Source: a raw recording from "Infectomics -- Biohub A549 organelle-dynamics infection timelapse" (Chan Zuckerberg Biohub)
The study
The archive collects live A549 human lung adenocarcinoma cells carrying fluorescent reporters, imaged in 3D over time on Mantis, a correlative label-free and light-sheet microscope, with or without virus, to follow organelles during infection. With this marker there are 45 dengue fields (five wells) and 9 uninfected control fields (one well).

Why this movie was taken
It is one of the dengue fields (MOI 5), not chosen for what it shows; it may be uneventful. Left panel: fluorescence, green = TOMM20 (mitochondria), magenta = pAL40 (viral infection reporter). From general knowledge, not the record, flavivirus sensors of this kind are anchored in the endoplasmic reticulum and enter the nucleus once cut by the viral protease. Right panel: label-free phase of the same field, one plane. 67 frames, 30 min apart, about 4 to 37 h after infection (taking the archive's 'hours post perturbation' as the first frame); 0.227 µm per pixel. Fluorescence is a projection that may not span the cells' whole depth, shown with gamma 0.7 and fixed contrast; the brightest parts can saturate. No bleaching, drift or focus correction was added.

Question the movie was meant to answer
Do the infection reporter, the mitochondria and the cells' shape change after dengue virus is added, and if so when and in which cells?

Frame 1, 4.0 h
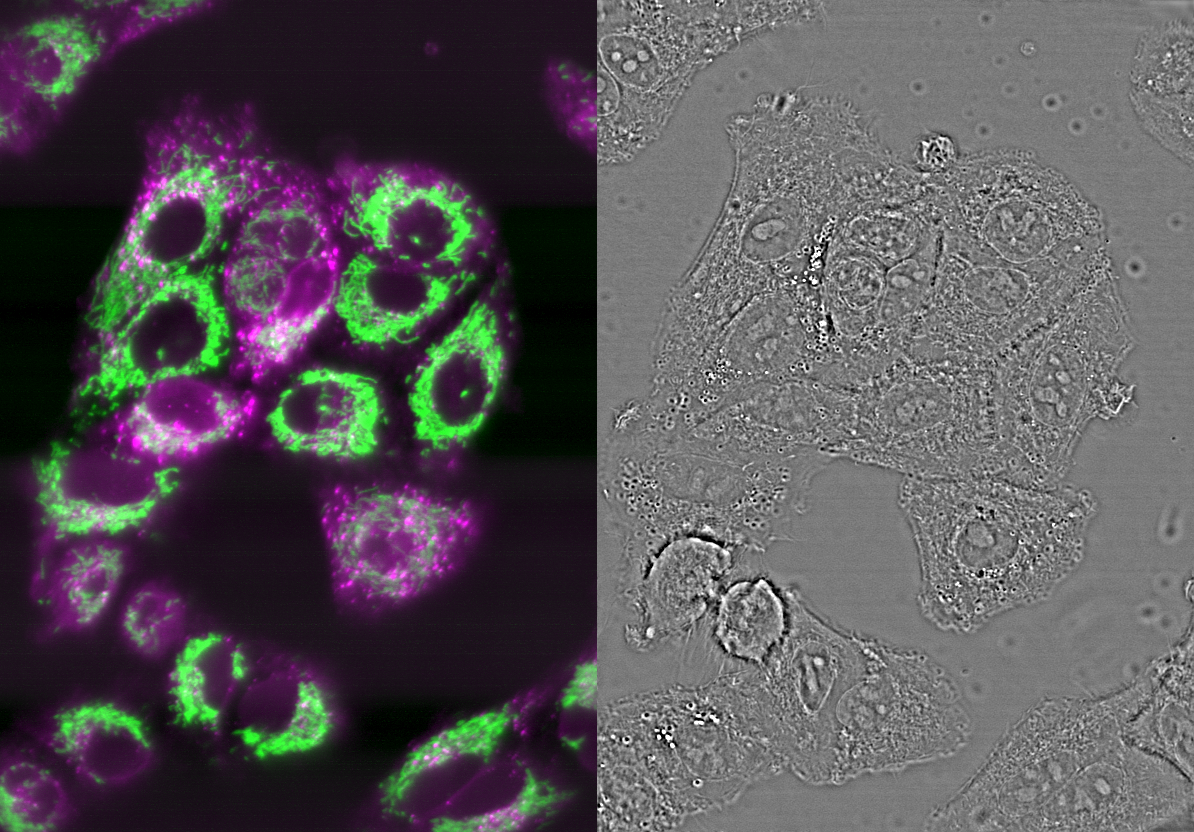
These A549 cells are lung epithelial cells growing as a flat, cohesive island with a few looser neighbours, and the experiment asks how dengue virus will remodel them. TOMM20 is a receptor of the import complex in the mitochondrial outer membrane, so it outlines the mitochondria, which constantly fuse, divide and travel along microtubules. Dengue copies its RNA on endoplasmic reticulum membranes, where its NS2B-NS3 protease cuts the viral polyprotein. If pAL40 is the usual kind of sensor, that protease would also free it to enter the nucleus.

At 4 h most cells look healthy: they are well spread, with clear nuclei and nucleoli in phase, and their mitochondria form dense perinuclear networks with threads reaching outward. TOMM20 brightness differs widely between cells, probably through uneven reporter expression. pAL40 varies too. Many nuclei are darker than their surroundings, but two cells in the island already have pAL40 across the nuclear area, and several carry cytoplasmic puncta, perhaps aggregates or lysosomes. Four hours is early for much viral protease, so this nuclear signal may be baseline leak or high expression; only a later rise would argue for infection. Two rounded cells below the island could be dividing, newly divided or loosely attached.

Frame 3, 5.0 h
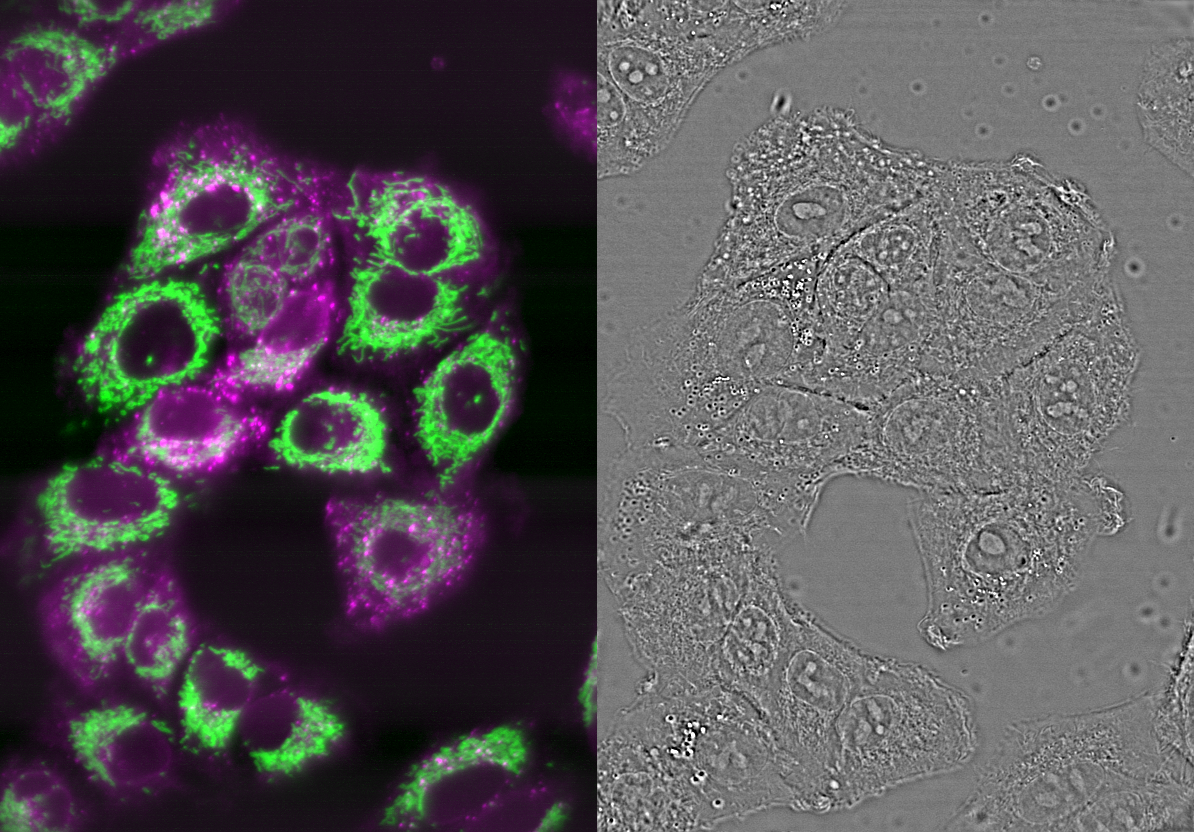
The two rounded cells below the island have flattened and joined their neighbours, most of the change coming in the first half hour. Their bright phase rims vanish, nuclei with nucleoli become visible, and TOMM20-marked mitochondria spread around each nucleus. Their pairing and quick spreading fit daughters re-adhering after division, as integrin adhesions and actin rebuild, but no division was seen, so late attachment remains possible. This makes virus-induced rounding unlikely.

The island is also rearranging. The upper-left cell pulls in the mitochondria-filled flank beside its neighbour and a sharper border appears between cells, while the looser cell below and to the right ruffles at one edge, probably through actin-driven protrusion. Mitochondria remain threadlike networks that reshape without clear fragmentation.

pAL40 stays across the nuclear area in the same two island cells without a clear rise, which favours baseline signal. One respread cell also shows diffuse pAL40 over its nuclear area, but its shape change prevents reading that as protease activity.

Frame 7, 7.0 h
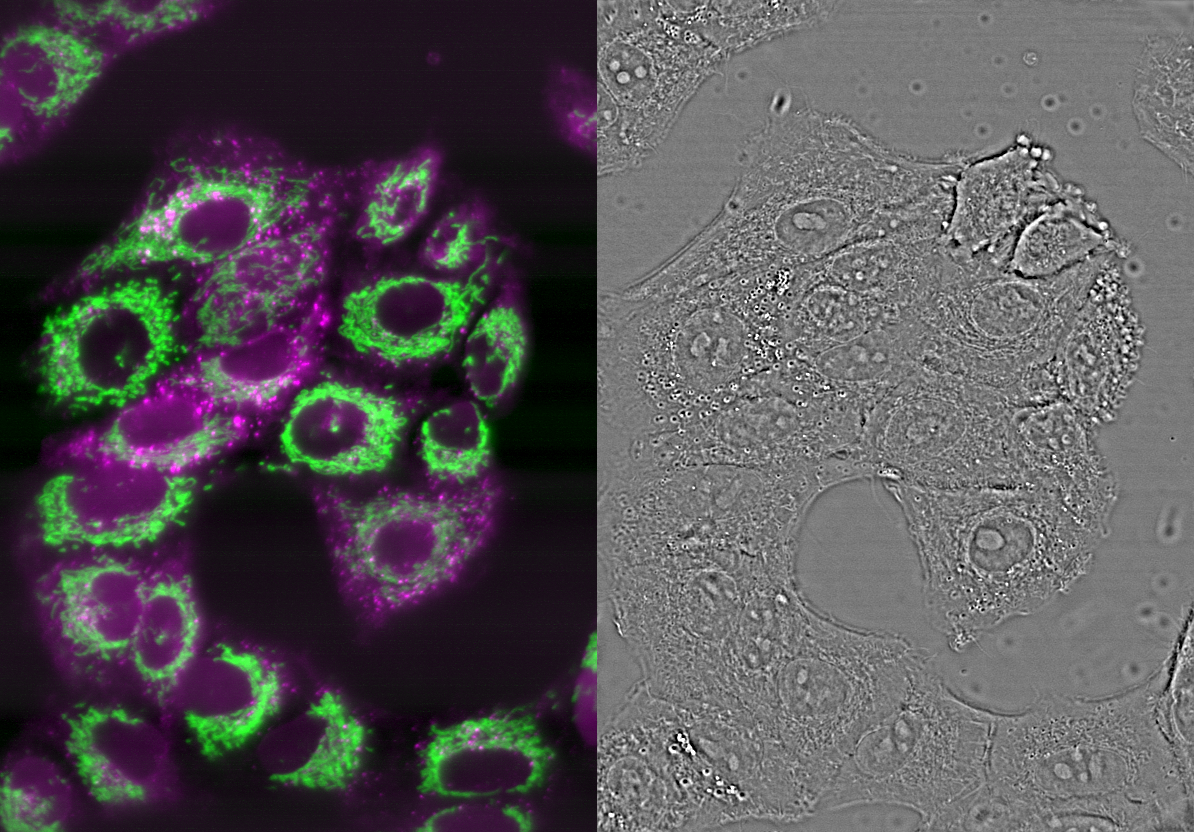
Two cells on the island's outer edge divide, so dengue exposure has not stopped the cell cycle here. The right-hand cell rounds by 6.0 h, its mitochondria scattered as short threads through the cell body. By 6.5 h it is two daughters, whose TOMM20 signal closes in around their nuclei as they flatten, one still blebbing at 7.0 h. The upper cell is still spread at 6.5 h but is two compact, blebbing cells by 7.0 h, probably just past cytokinesis. In other cells, mitotic kinase signalling promotes mitochondrial fission through Drp1, which shares mitochondria between daughters; these threads need not be viral damage.

These divisions strengthen the reading of the earlier rounded pair as daughters. That pair stays side by side, nuclei about 14 µm apart, as sisters often do while they rebuild contacts with each other and their neighbours.

pAL40 stays nuclear in the original two cells without a sustained rise, as their cytoplasmic signal dims. The left-edge cell's nuclear area brightens slightly, perhaps early sensor cleavage but possibly a change in shape or focus.

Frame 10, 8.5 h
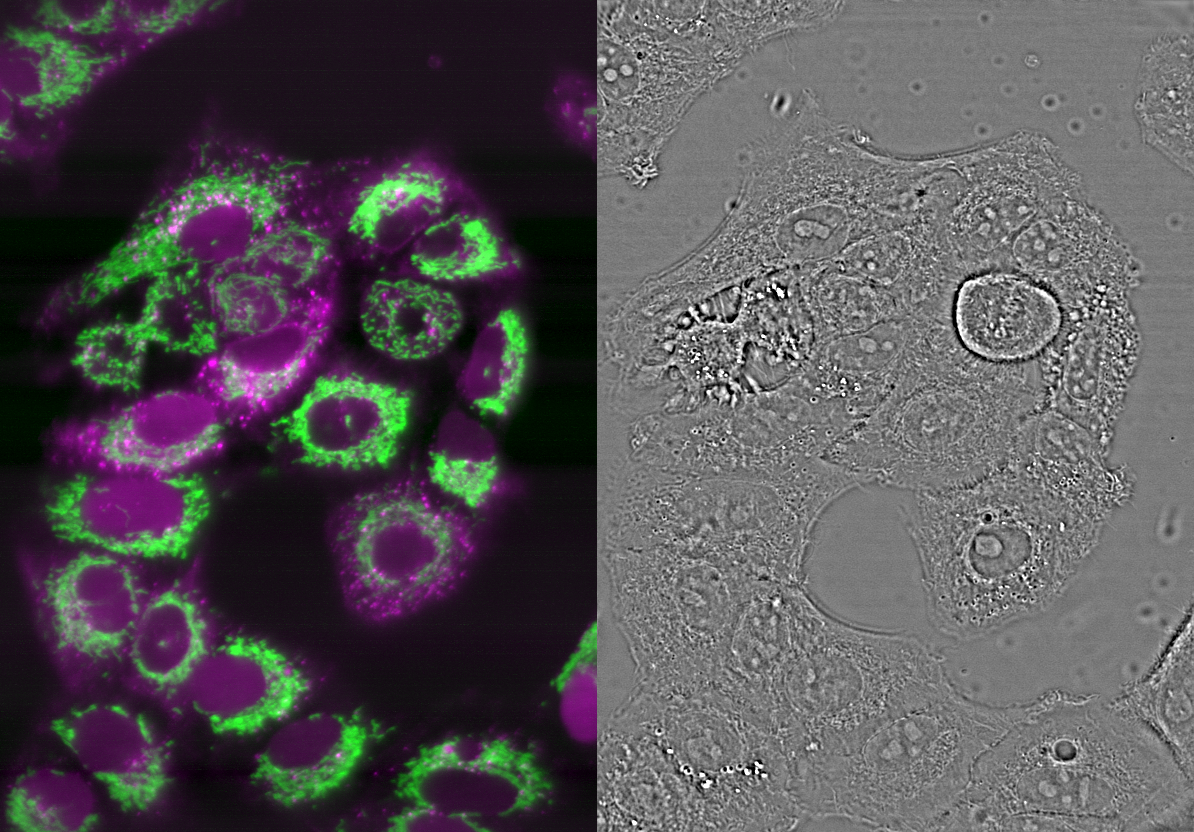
Two more island cells enter mitosis, so the cell cycle still runs at 8.5 h. The granule-rich cell on the left flank contracts by 8.0 h, and its TOMM20 network breaks into short pieces; by 8.5 h two blebbing lobes share a narrow mitochondria-filled neck, so cytokinesis is under way. The right inner cell goes from spread at 8.0 h to round at 8.5 h, with short mitochondria ringing a cleared centre, probably the spindle and chromosomes. Neighbouring interphase cells keep threadlike networks, which ties this fragmentation to division rather than infection.

The upper daughters flatten by 7.5 h and have clear nucleoli by 8.0 h.

pAL40 now rises steadily over the left-edge cell's nuclear area, strengthening the earlier hint of a change there. It also rises in both right-hand daughters and several lower cells, while the central cell stays dim. Early protease cleavage is possible, but flattening after mitosis and mitochondria moving off the nucleus could contribute in the daughters.

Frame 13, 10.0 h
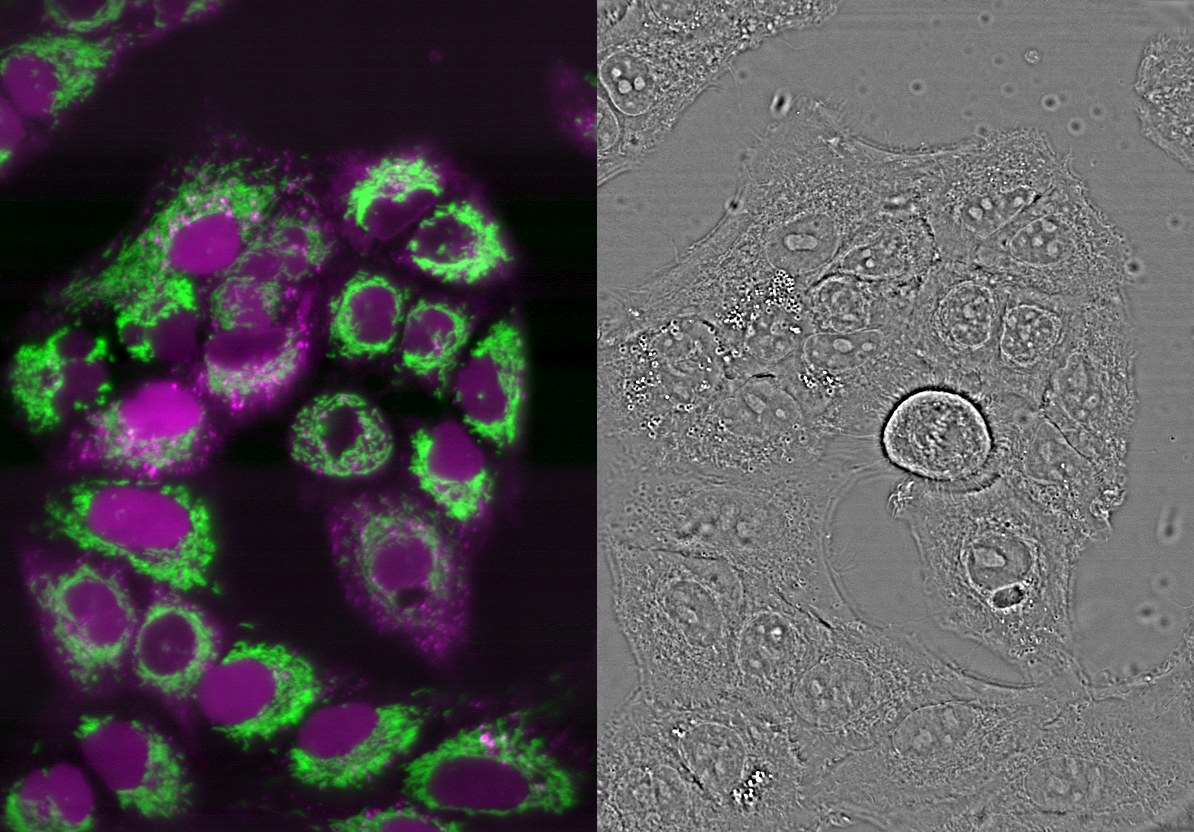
The strongest sign of infection so far appears in the puncta-rich cell just below the dividing granule-rich cell. Its nuclear pAL40 climbs through 9.5 h, then steps up by 10.0 h to the brightest in the island, while its cytoplasmic signal and puncta thin out. The cell stays spread and did not divide, so the shift fits viral protease freeing the sensor from the ER, though the nucleus also becomes slightly more compact. The upper-left cell's nucleus brightens more modestly. Both keep threadlike TOMM20 networks, so no mitochondrial collapse accompanies the rise.

Division continues. The granule-rich cell is two daughters by 9.0 h, both inheriting granules. The right inner cell is in cytokinesis at 9.0 h, and its daughters have mitochondria ringed around new nuclei by 9.5 h. The dim central cell rounds between 9.5 and 10.0 h, its short mitochondria surrounding a probable metaphase plate.

The looser lower-right cell forms vacuoles beside its nucleus at 9.5 h, with one large one at 10.0 h, perhaps through fusion of macropinosomes. They exclude both markers.

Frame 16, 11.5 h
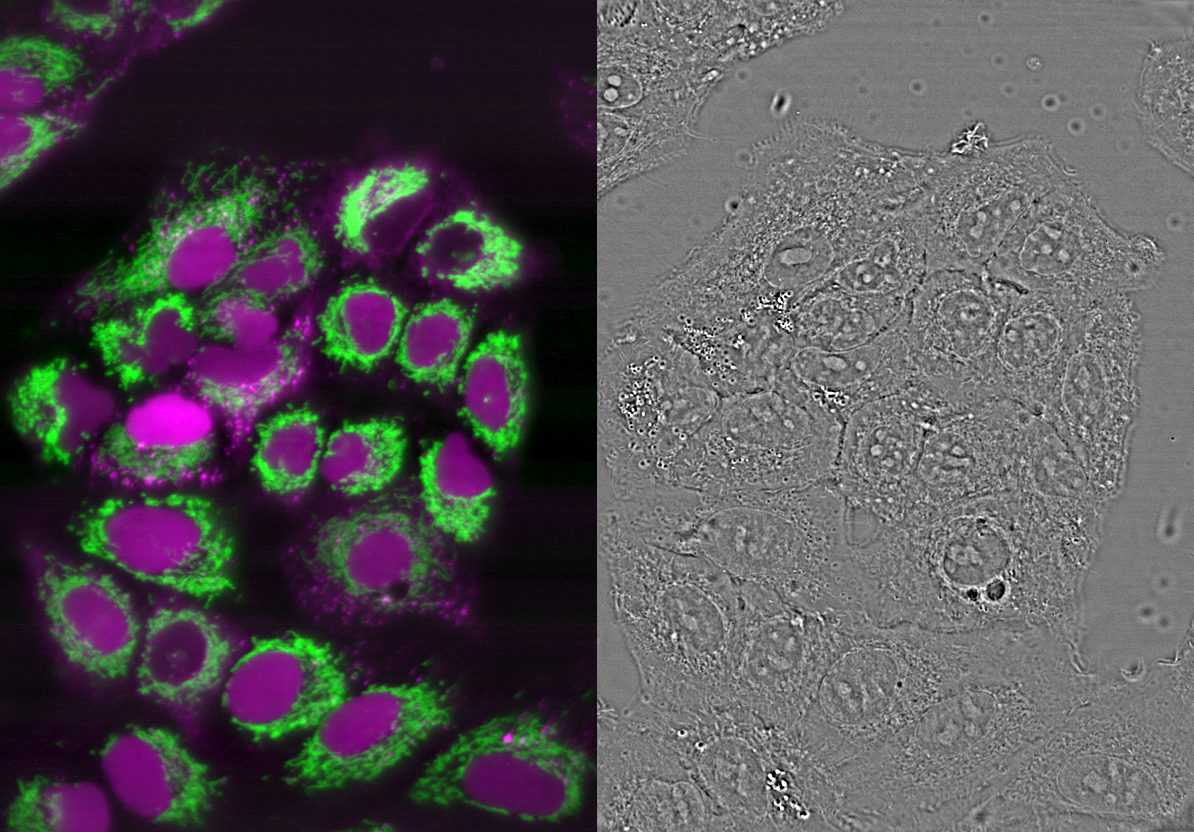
The puncta-rich cell below the granule-rich daughters strengthens as the leading infection candidate. Its nuclear pAL40 keeps rising, and by 11.5 h it is near the display limit. The nucleus no longer shrinks noticeably, so compaction explains little of this rise; continued protease cleavage and nuclear import fit better. Some puncta persist at its edge, and its TOMM20 threads remain beside the nucleus.

The central cell completes division by 10.5 h, and its daughters flatten and rebuild mitochondrial networks around their nuclei. Both gain nuclear pAL40, as do the right inner daughters, but nuclear import and spreading after mitosis could contribute. The looser lower-right cell's nucleus also brightens without division. The two upper daughters and one small lower cell stay dim, so the change is not uniform across the field.

The central daughters and the looser cell spread into the gap between them, closing it by 11.5 h, probably through actin-driven protrusion. The looser cell's large vacuole shrinks, then two small ones appear, suggesting dynamic uptake and fusion rather than progressive vacuolation.

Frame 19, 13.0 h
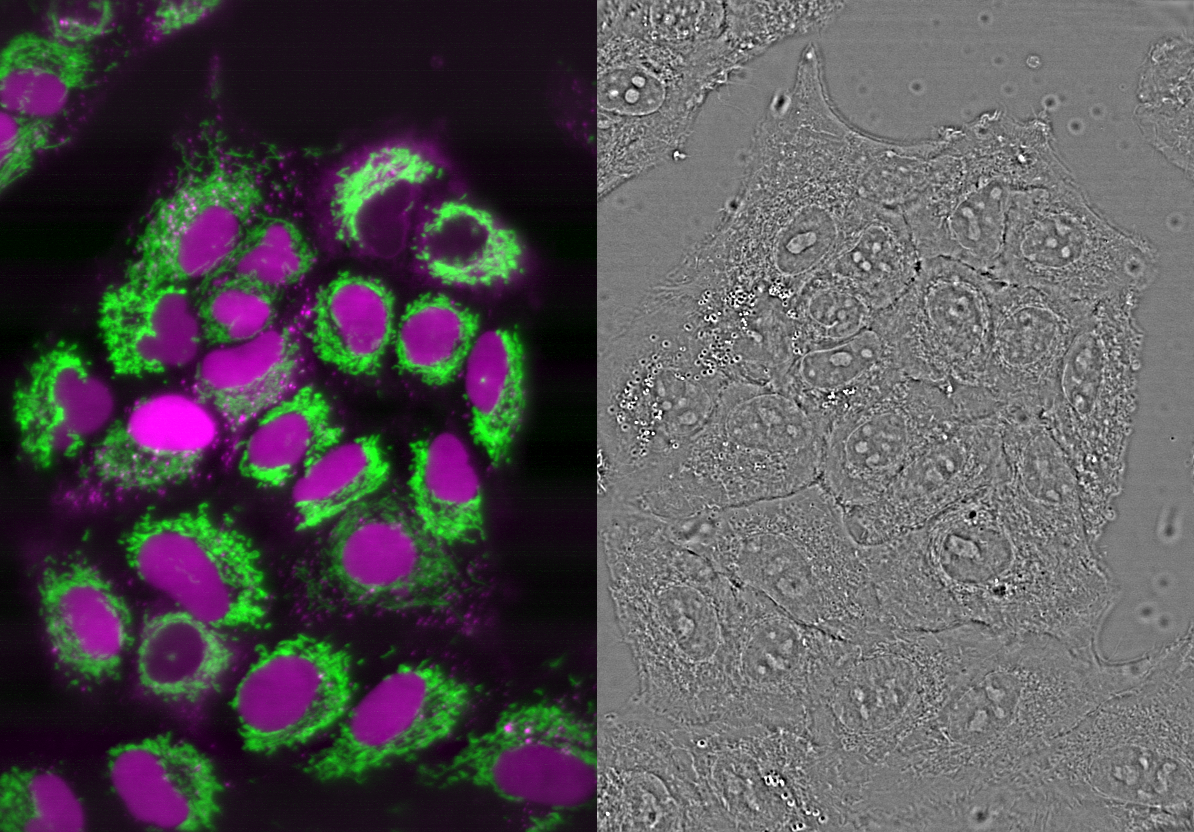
The cell just above the leading infection candidate may now be following it: its crescent-shaped nucleus gains pAL40 at every time point, reaching about 1.6 times its 11.5 h level by 13.0 h, while its cytoplasmic puncta become sparser. Two small neighbours above it also brighten over their nuclei without dividing. Protease activity rising in more cells could explain this, but mitochondria also shift off these nuclei and focus may contribute. The leading cell is saturated, so any further rise is hidden, though its remaining puncta thin. The upper daughters and small lower cell stay dim.

No cell divides in this interval, and TOMM20 networks stay threadlike in bright and dim cells alike. The central daughters elongate side by side, and the large cell to their lower left bends its nucleus, probably under cytoskeletal tension or crowding. The upper-left cell pulls in its left flank and extends a pointed process upward by 13.0 h, as a migrating cell would.

The looser cell's two vacuoles become one by 12.5 h, perhaps by fusion, and this has largely disappeared by 13.0 h, supporting reversible turnover.

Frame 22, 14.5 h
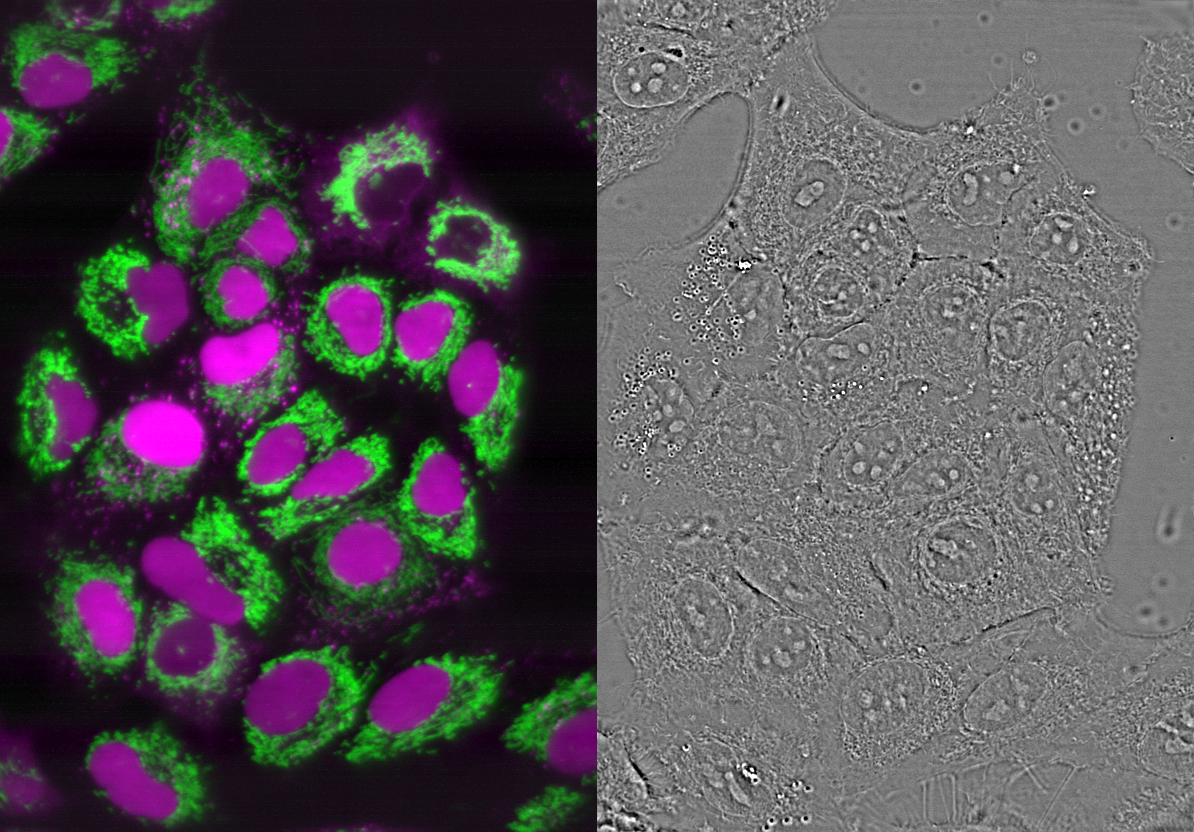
The crescent-nucleus cell now joins its lower neighbour as a strong infection candidate. Its nuclear pAL40 steps up by about half between 13.5 and 14.0 h, then holds near the display limit at 14.5 h. It neither rounds nor divides, and the nucleus keeps its size and indented shape through the step, so compaction explains the rise poorly; protease cleavage followed by nuclear import fits better. Its TOMM20 threads persist beside the nucleus. The two cells are adjacent, but they could have been infected separately by the original virus, so their position does not show spread.

The lower left-edge cell brightens more modestly, and the small lower cell may be starting to, while the upper daughters stay dim.

A cell at the lower-left corner rounds by 14.0 h, probably entering mitosis, but it is cut by the field edge. The upper-left cell's process ruffles, then meets the neighbouring group by 14.0 h; its smooth concave flanks suggest contractile actin between adhesions. Bright vesicles or droplets accumulate along the right-edge cell's outer margin, without a matching pAL40 jump.

